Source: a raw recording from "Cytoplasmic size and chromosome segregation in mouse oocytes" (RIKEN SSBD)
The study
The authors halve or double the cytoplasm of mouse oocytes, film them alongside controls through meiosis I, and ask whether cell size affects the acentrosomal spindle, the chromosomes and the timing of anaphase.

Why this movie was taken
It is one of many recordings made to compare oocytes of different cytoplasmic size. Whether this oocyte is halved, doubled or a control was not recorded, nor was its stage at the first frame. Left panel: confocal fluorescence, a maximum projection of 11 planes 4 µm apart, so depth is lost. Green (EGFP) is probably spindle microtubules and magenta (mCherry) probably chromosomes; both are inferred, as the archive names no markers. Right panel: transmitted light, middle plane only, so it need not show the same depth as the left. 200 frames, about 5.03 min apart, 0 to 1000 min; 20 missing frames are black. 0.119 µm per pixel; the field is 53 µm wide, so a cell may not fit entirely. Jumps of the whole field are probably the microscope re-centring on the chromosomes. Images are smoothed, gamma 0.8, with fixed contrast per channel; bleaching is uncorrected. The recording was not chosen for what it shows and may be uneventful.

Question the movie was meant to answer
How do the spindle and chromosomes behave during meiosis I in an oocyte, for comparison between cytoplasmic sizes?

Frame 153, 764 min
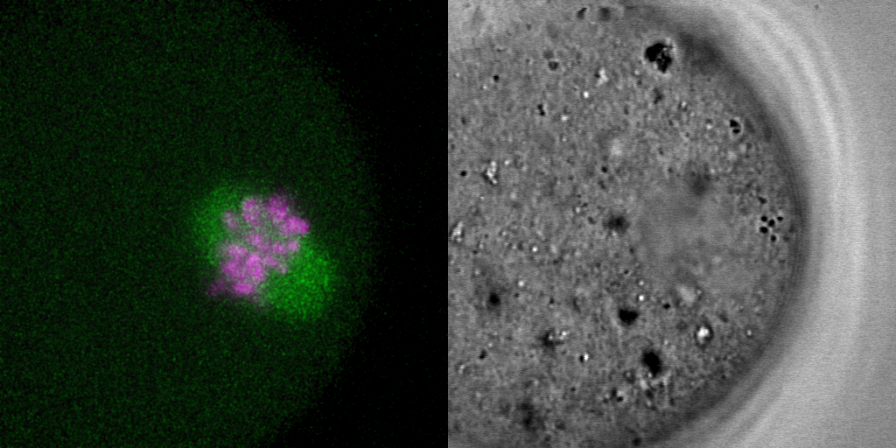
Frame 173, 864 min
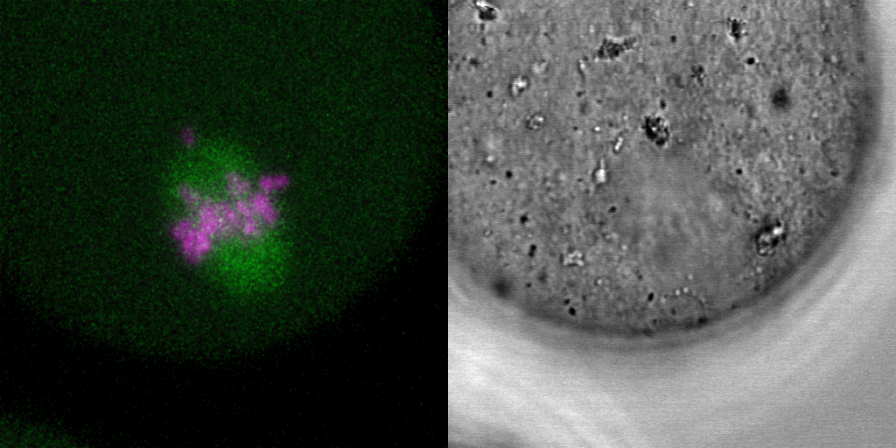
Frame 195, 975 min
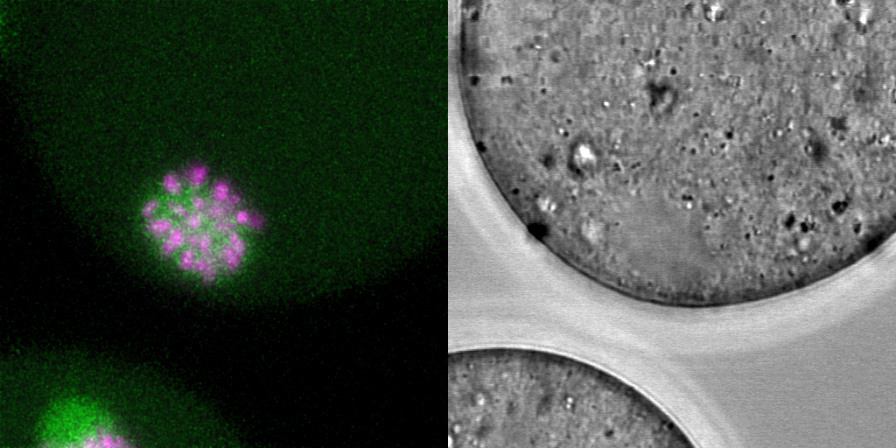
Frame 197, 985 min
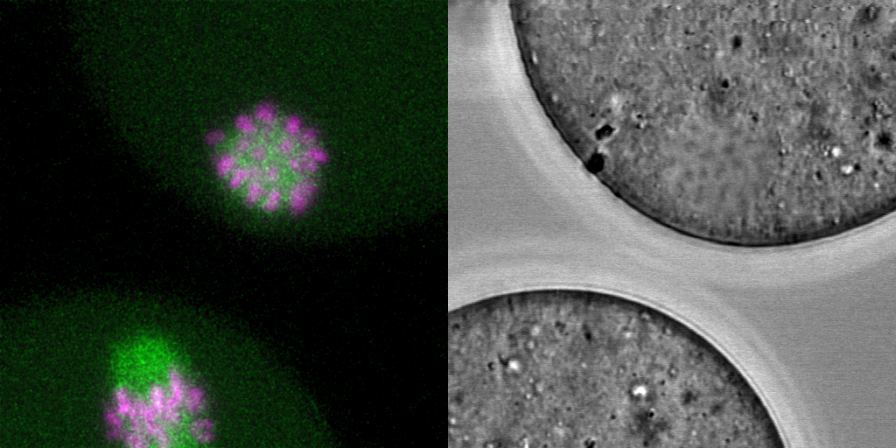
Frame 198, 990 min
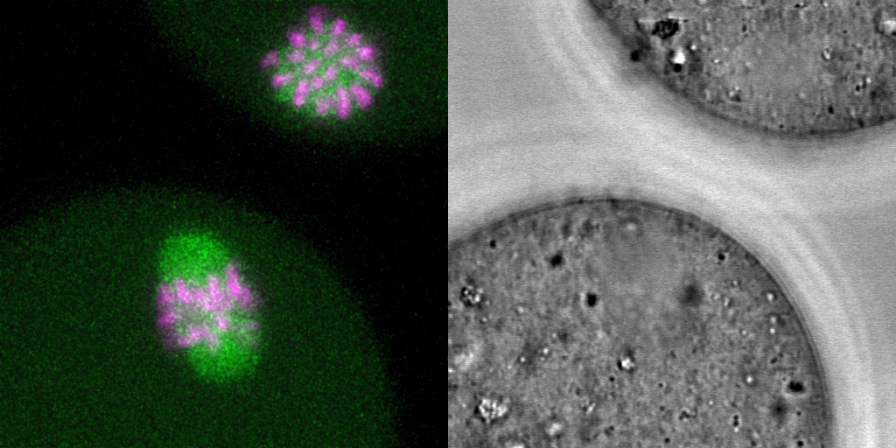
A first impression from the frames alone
A small dim chromosome body sits at or beyond one spindle pole for much of about 100 min while the plate stays intact. Seen: at 824, 864 and 910 min a body smaller and dimmer than the plate chromosomes lies about 10 µm from the plate, at or just past the visible edge of the microtubule mass. The notes place it there in most frames from 869 to 930 min. Inference: it could be a single chromatid after early loss of centromeric cohesin, or a dyad attached to one pole. A single chromatid cannot biorient, so residence at a pole fits, and its small size hints at this. Identity across tilted frames is not proven, and depth could cause dimness.

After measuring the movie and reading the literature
Small chromosome piece seen near both spindle poles
In one mouse egg filmed at its second division, a small dim chromosome body, possibly a single separated sister chromatid, lay off the central plate in 25 of 27 readable frames, first on one side of the spindle and then on the other, before rejoining the plate.

The tests that would identify this body, a centromere marker and signal in raw planes, could not be run. What follows is one oocyte, described from a maximum projection.

The second oocyte followed in this movie reaches metaphase II. From about frame 157 a small chromosome body leaves the plate, and it is separate in 25 of 27 decoded frames between 159 and 187. It turns with the spindle and lies 5-12 µm from the plate along its axis, sometimes outside the visible microtubule edge. The first reader's sighting is real.

Its history differs from the one described. In all 8 decoded frames from 159 to 167 a body is on one side. None is separate in 168, frame 169 is missing, and in 17 of 18 decoded frames from 170 to 187 it is on the opposite side, before it merges with the plate by 189. Small bodies are on both sides at once in frames 159 and 160. One body crossing and two exchanging fit equally; it is not residence at one pole.

The amount of chromatin is only suggestive. As a fraction of plate signal, 28 of 28 measurements are 0.024 or less, the brightest single one 0.022; a mean dyad should be 0.05 and a mean chromatid 0.025. But presumably intact objects measured the same way scatter: 0.042-0.051 in this movie's meiosis I, 0.018-0.040 in L31 meiosis I, 0.009-0.094 in L42 meiosis II, and earlier bodies in this same spindle 0.011-0.036. Planes 4 µm apart and projection lower such values, and a whole dyad of the smallest mouse chromosome would also carry about 0.02. Some frames look two-lobed, and polar views do not settle the chromosome count. I put separated chromatids at about 0.5, a small intact dyad at 0.3 and a larger dimmed dyad at 0.15.

Of two other movies with a usable metaphase II plate, neither shows a late excursion; L42 has isolated bodies only while chromosomes congress. Three oocytes say nothing about frequency or cytoplasmic size, and the origin is unknown because this oocyte's first anaphase was not filmed from its start.

The source abstract does not mention this, and the full paper could not be found. The nearest result opened is PMC11442388, where centromere-labelled single chromatids in metaphase II oocytes oscillate between poles or stay in the plate; scattered chromatids also commonly realign (PMC9858517). What is left is at most one unproven instance of a known behaviour.

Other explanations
1. An intact small dyad (chromosome 19 class), syntelically or weakly attached, oscillating: about 0.3. From established genome size (about 61 Mb of 2.7 Gb) it would carry about 0.02 of the chromatin, the same as the brightest single-body value. Two-lobed look in some frames and return to the plate fit. Against: two small bodies at once in 159-160, although one could be a stretched plate chromosome.

2. A larger dyad dimmed by depth or falling between planes: about 0.15. For: control objects scatter down to 0.014-0.03. Against: 28 of 28 low, including frames where the body looks sharp (161, 164, 172, 185).

3. A chromosome fragment, for example from light damage: about 0.04. No breakage seen; return to the plate is unexpected without a centromere.

4. Noise, debris or a polar-body remnant: about 0.01. It follows the spindle and joins the plate.

Cause (age, imaging damage, cytoplasm size, predivision at MI) is untested; MI anaphase of this oocyte was not filmed from its start.

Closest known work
NEAREST: PMC11442388 (opened, passages): live imaging of Sycp3-null mouse oocytes with labelled centromeres; single chromatids crossed the equator at prometaphase II and at metaphase II either oscillated between poles or stayed in the plate. Same: stage, species, behaviour. Different: identity proven there by centromeres in a mutant; here a chromatin marker only, in an oocyte of unrecorded treatment. What is left as new: at most one unproven instance, with a stay of about 85 min on one side.

PMC9858517 (opened, passages): chromatids separated by partial Rec8 loss in MII eggs scatter; about 62% of misaligned ones realign within 3 h in controls. Same: excursion and return. Different: induced cohesion loss, many chromatids.

PMC4507009 (opened, passages): univalents give predivision at MI and chromatids at MII. A possible origin, not tested here.

PMC6680117 (opened, passages): 3D tracking of normal MII; syntelic chromosomes near poles in early prometaphase II, up to 15 µm away. Different: early stage in the passages read.

PMC9282850 (opened, passages): in aged mice anaphase II can start with a misaligned chromosome at a pole. Different: read out at anaphase II.

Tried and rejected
Noise, drift, saturation and repeated frames: rejected from tracking, channel maxima and frame-by-frame views. Could projection produce it? Not the existence or the axial separation, which reappear over many spindle orientations; but maximum projection with planes 4 µm apart can lower the body's signal, can merge it with the plate (168, 177), can make it seem beyond the microtubule edge when it lies above or below the spindle, and adds haze to the plate total. So dimness and 'beyond the pole' are projection-sensitive. Chromosome counting in polar views: inconclusive, 17-21 peaks. Residence at one pole: rejected. Finding the source paper: four searches failed.

